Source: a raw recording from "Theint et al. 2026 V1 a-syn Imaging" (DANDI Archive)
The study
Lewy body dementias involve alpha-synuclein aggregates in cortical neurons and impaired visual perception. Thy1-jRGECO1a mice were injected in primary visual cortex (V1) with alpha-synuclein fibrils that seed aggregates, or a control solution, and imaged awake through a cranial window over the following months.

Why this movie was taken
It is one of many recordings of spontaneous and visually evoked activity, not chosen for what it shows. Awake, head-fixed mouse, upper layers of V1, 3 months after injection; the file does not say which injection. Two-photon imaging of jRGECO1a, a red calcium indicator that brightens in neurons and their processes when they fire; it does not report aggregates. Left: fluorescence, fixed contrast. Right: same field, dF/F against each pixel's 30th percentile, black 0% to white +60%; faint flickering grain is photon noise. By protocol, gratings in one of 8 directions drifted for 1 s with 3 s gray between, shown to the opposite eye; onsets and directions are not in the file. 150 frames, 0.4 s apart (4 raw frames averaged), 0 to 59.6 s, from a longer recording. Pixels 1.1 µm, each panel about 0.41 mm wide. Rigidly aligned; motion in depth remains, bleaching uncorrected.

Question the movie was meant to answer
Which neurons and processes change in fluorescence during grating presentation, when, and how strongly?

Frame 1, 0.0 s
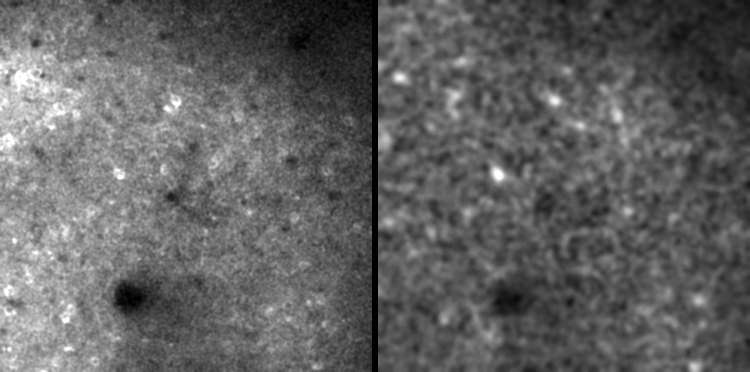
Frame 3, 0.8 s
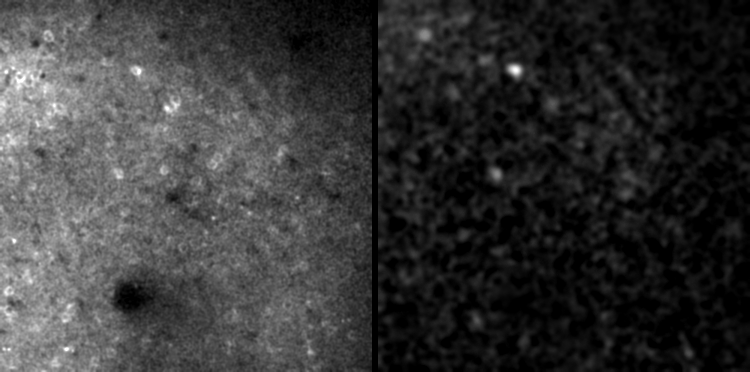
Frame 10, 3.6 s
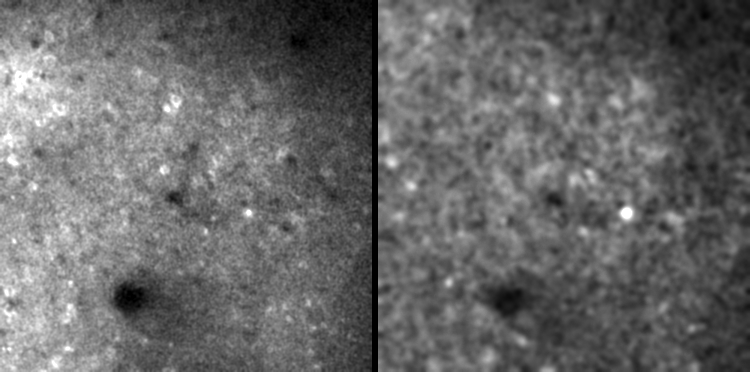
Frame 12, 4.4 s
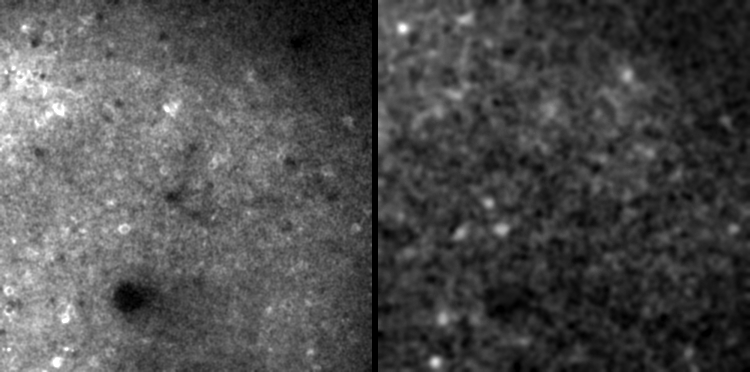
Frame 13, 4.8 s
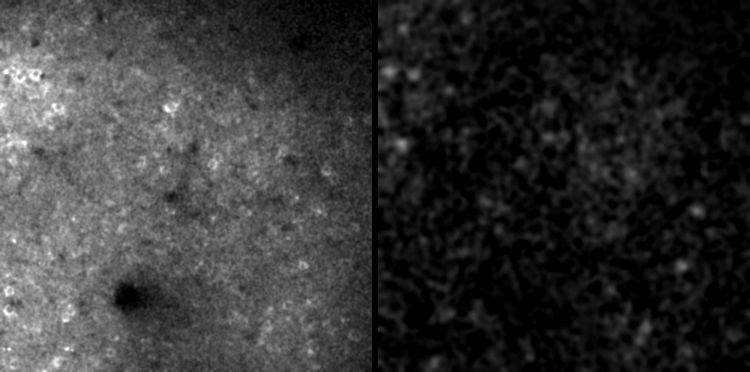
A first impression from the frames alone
The imaged slice changes focus in step with the roughly 4 s cycle. Which rings are sharp changes with the neuropil rhythm. Left-cluster rings blur during broad rises (7.6 s) and sharpen as they end (4.8, 8.8, 16.8, 28.8 s). The earlier analysis found the same in another grating recording of this mouse but not with a black screen. Random brain motion would not do this. The animal probably makes a small stereotyped movement at each grating, or changes posture with arousal. If so, part of any apparent visual response here is behavioural or optical, which matters for comparing seeded and control mice.

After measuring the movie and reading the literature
Gratings drive cells; no clear focus cycle here
In this mouse visual cortex movie the ring-shaped cells seem to sharpen and blur every 4 seconds mainly because neurons brighten with each visual stimulus, while dark vessels and gaps that carry no calcium signal change by only about 1 percent.

Depth itself cannot be measured here: there is no z-stack, onset log, behaviour video or calcium-independent dye. I could test only whether structures without indicator change with the rhythm.

The rhythm is real. Mean fluorescence in the main clip peaks at 0.250 Hz, the protocol's repeat rate. It recurs in 4 of 4 other grating clips and is not significant in this mouse's black-screen clip.

It is mostly cells. Of the 40 most active sites 22 lock to the cycle, against 1 of 40 with a black screen, and each of the 22 responds clearly in at most 6 of 15 cycles. Direction selectivity would do that (inference); a stereotyped movement at every grating would not. Locked components map to soma-sized spots.

A clear focus cycle is absent. The left cluster's contrast does not lock (p=0.18), and the frames named sharp rank from the 11th to the 96th percentile. Fine detail at 40 dark gaps away from active cells is 1.2% lower in bright phases (se 1.4; 9 of 15 cycles), where an added half-pixel blur gives 6.2%. The measure sees real defocus: when mouse 899 loses focus at about 23-26 s, fine detail drops to 0.65 of normal.

Several results go the other way. Gaps do lock weakly (r=0.085 v null 0.062), including those with quiet neighbours (p=0.025), so spill-over from cells is not the shown cause. Coarser detail is about 1% lower in 12 of 15 cycles. Field-wide bright contrast and dark shape also lock. Fine detail softens with brightness irrespective of the cycle, slope 0.71, against 0.94 with black screen; jitter within averaged frames could do this. In two other mice the locked loss is larger: 2.9% in 13 of 15 cycles (6000, weighted to fine detail as defocus would be) and 4.5% in 12 of 15 (6197, flat across scales). In 711, the second grating clip of mouse 1148, fine detail changes by 0.5% (9 of 15), which does not bear out the first reader's other-recording claim, though its dark depth and coarse detail lock.

So a minor optical or vascular addition is likely, but its cause is untested. It does not explain the visible ring changes here.

The nearest paper opened, PMC12119086, found no stimulus-driven brain movement at gratings but a vessel-linked GFP decrease. Running shifts depth by microns (PMC7318612). The source paper could not be opened. Low interest: grating-locked calcium activity, with a small addition worth a control.

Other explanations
1. Stimulus-locked depth change large enough to make the rings blur visibly in this clip: about 4%. Against: fine detail null; known defocus cuts fine detail most (to 0.65, 0.80, 0.93 in fine to coarse bands), whereas here only the coarsest locks. For: weak void locking.
2. Tiny locked depth shift or within-frame jitter as a minor part: about 30%. For: softening with brightness; in 6000 the loss is fine-weighted (-2.9, -2.0, -1.0%), as defocus would be. Against: main clip fine band p=0.81, 711 null, blur coefficient locked in 0 of 4 other gratings.
3. Vessel dilation, haemoglobin, or out-of-focus calcium light filling the voids as a minor part: about 35%. For: coarse or flat profile (main; 6197 -4.5, -3.5, -3.5%). Against: no vessel or calcium-free channel to test it.
4. Monitor light leak as main cause: about 2%. Rise is proportional, 9.4% in darkest 2% v 9.9% in bright 40%; less excluded in 6197 (16% v 10%).
5. Residual in-plane motion: about 2%; dx, dy p=0.33, but rigid shifts had already been removed.
6. Movement or arousal driving neurons without moving the plane: untestable; compatible with the best explanation.

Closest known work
PMC12119086 (passages opened), nearest: GFP two-photon in mouse V1 with gratings. Same question of non-calcium stimulus-locked signal. Reports no evidence of stimulus-driven brain movement at gratings (x-y shifts; visible z-motion excluded), and a GFP decrease linked to vessels; warns of display light leaks. Differs: no depth-sensitive structure measure, not jRGECO1a. Left as new: only the roughly 1-5% locked change at voids, small and of unknown cause.
PMC7318612 (passages opened): axial shifts of several microns in V1 with running, corrected from vessels. Differs: tied to running, not each grating.
PMC9905016 (passages opened): sounds evoke stereotyped body movements that predict V1 activity; behaviour did not explain video-evoked V1 activity as the visual model did. Differs: electrodes, sounds, no focus.
PMC5519560 (abstract opening only): V1 neuropil strongly modulated by moving gratings. Differs: OGB and GCaMP6s, no alpha-synuclein.

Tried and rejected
The 'dark region' PCA looked strongly locked (fold r2 0.38-0.53) but its mask included responding cells. Phase-averaged image correlation (same phase 0.951, opposite 0.934) was dropped: it barely saw the known defocus (0.903 v 0.895). The quiet-pixel contrast coefficient does not respond to added blur, so its locking is not specific for defocus; contrast and blur coefficients are also collinear. The idea that void locking is spill-over from active cells was tested and not supported. My earlier argument that a ring-amplitude slope near 1 excludes defocus was too strong: it weights coarse detail, and the fine-band slope is 0.71. 
Processing: fixed contrast and gamma were inverted before measuring; saturation 0.06%. The dF/F panel exaggerates global flashes, so only the left panel was used. Averaging 4 raw frames hides events under 0.4 s and can itself soften frames in which the brain jitters; prior rigid alignment removed bulk shifts; 10 frames equal exactly 4 s. The 60 s excerpt holds 15 cycles per movie.

